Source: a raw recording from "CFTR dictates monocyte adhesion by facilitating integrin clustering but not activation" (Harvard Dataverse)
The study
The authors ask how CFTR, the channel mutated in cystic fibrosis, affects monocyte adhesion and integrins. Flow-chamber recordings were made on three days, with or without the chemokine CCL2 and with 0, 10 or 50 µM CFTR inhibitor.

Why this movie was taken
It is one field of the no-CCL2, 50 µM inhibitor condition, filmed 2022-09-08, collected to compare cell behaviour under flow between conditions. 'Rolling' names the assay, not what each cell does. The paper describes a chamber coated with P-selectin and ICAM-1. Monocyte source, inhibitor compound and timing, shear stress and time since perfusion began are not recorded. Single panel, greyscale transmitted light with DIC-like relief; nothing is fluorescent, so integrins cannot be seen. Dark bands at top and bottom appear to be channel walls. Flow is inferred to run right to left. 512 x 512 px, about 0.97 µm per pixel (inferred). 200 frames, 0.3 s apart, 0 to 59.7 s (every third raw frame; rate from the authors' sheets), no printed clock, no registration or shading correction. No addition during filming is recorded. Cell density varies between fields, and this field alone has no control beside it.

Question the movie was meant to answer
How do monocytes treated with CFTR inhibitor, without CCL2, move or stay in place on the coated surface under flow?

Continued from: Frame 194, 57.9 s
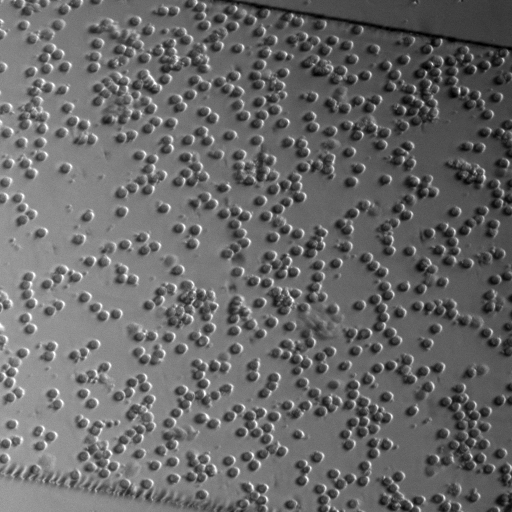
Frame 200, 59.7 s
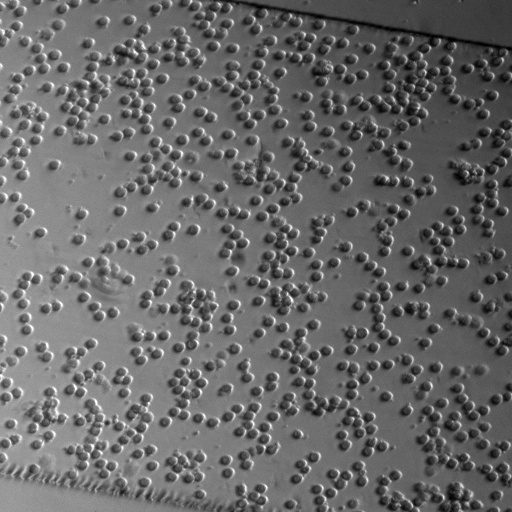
The downstream held clump again exchanges its catch while its granular core stays put. The arriving aggregate glances off the upstream held clump at 58.2 s and slows from over 100 to about 50 µm/s. It strings across the gap, behind the group already bunched there, and reaches the downstream clump by 59.1 s. Monocytes held on that clump's flank blur at 58.8–59.1 s. By 59.4 s the gap has largely emptied and a streak leaves from the clump's downstream side, blurring away at well over 100 µm/s. The newcomers probably displaced weakly bonded cells by contact or added drag, but many newcomers probably slid past and left too, so the clump passes cells on rather than simply growing.

Near the lower wall, another aggregate travels at up to about 140 µm/s, then brakes to about 20 µm/s on two creeping cells.

Most unobstructed monocytes still creep at about 0.5–4 µm/s, round and unspread; about a fifth do not shift measurably. The movie ends with rolling-like motion, contact-driven capture and loss, and minority holding. It cannot separate integrin bonds from other anchors or show what CFTR inhibition changed.

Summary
Monocytes on P-selectin and ICAM-1 can roll as PSGL-1–P-selectin bonds break and re-form; activated β2 integrins can then arrest them on ICAM-1. Bonds and integrin state are inferred here. The surface was already crowded at 0 s and remained so at 59.7 s. Most cells crept downstream throughout, with a median near 1.4 µm/s and most between 0.5 and 4 µm/s, round and unspread. About one in five, isolated cells included, moved less than 1 µm in 3 s, and that share did not rise. Many single cells held for 20 s or more; about a quarter of long-tracked cells both crept and stalled. A few pale, low-relief bodies also stayed put and could be flattened, damaged or out-of-focus cells.

Aggregates behaved differently. They broke loose at tens to over 100 µm/s (7.2, 18.0 s), then slowed and opened into low rows or nets (19.2, 22.5, 28.2 s), probably because more cells reached P-selectin. Many slipped again, so landing was not arrest. Slow cells and anchored clumps braked or caught arrivals (10.5, 25.2, 54.9 s). Two mid-chamber clumps lasted the whole minute while losing and regaining outer cells. The downstream one kept its core fixed and exchanged cells from about 9 s to the end. The upstream one was less rigid: its core shifted about 5 µm in the first 12 s and roughly 10 µm overall, and it shed a rosette by 36.6 s.

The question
Partly answered. In this inhibitor, no-CCL2 field, most monocytes moved slowly along the surface as if rolling, a steady minority held without visible spreading, and aggregates alternated between fast slipping and re-catching. The 0–3.6 s frames show the creeping, which persists to 59.7 s; 13.5, 54.9 and 57.9 s show nearly stationary cells; 18.0–19.2 s shows slip and re-catch; 58.2–59.4 s shows capture and loss at a held clump.

The movie does not prove that creeping is P-selectin rolling, since contact drag remains possible, or that holding uses integrins. Other fields filmed that day give context, measured the same way. A second inhibitor, no-CCL2 field matches this one (median 1.5 µm/s, 22% nearly stationary). Two uninhibited, no-CCL2 fields disagree: one creeps similarly (1.2 µm/s, 23%), while in the other about 79% barely move. In two CCL2 fields, one without inhibitor and one at 10 µM, about 84–90% barely move. These single, less crowded fields of unknown shear suggest that CCL2 favours arrest, but field-to-field variation prevents any claim about CFTR inhibition. Clumping also makes simple counts of stopped cells misleading.

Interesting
1. Anchored clumps keep a granular core while outer monocytes turn over (8.7–9.9, 33–37.2, 45–59.7 s). Platelets, debris or a few firmly bound cells could seed secondary capture. The turnover is clear; the core's identity is uncertain. Label platelets (CD41) and monocytes (CD14), then repeat with platelet-depleted cells and a filtered suspension.

2. Aggregates slow as they open into rows, then often slip again (19.2, 26.7–28.2, 49.5–51.9 s). Sharing drag among more surface bonds could explain the braking; settling into slower near-wall flow could too. The pattern is well supported, the mechanism moderately. Vary shear and P-selectin density, block PSGL-1, and image from the side.

3. A minority of isolated, round cells hold while similar neighbours creep (13.5, 54.9 s). This could reflect differences in integrin activation or clustering, PSGL-1 number or local coating. In other work, CFTR-deficient monocytes clustered integrins poorly although activation was normal [PMC13685610], so an activation reporter alone could miss an effect. The behaviour is clear; the cause is unknown. Track single cells with an integrin-activation reporter antibody and image integrin clusters, block β2 integrins or ICAM-1, map the coating, and compare inhibitor with vehicle over many fields.

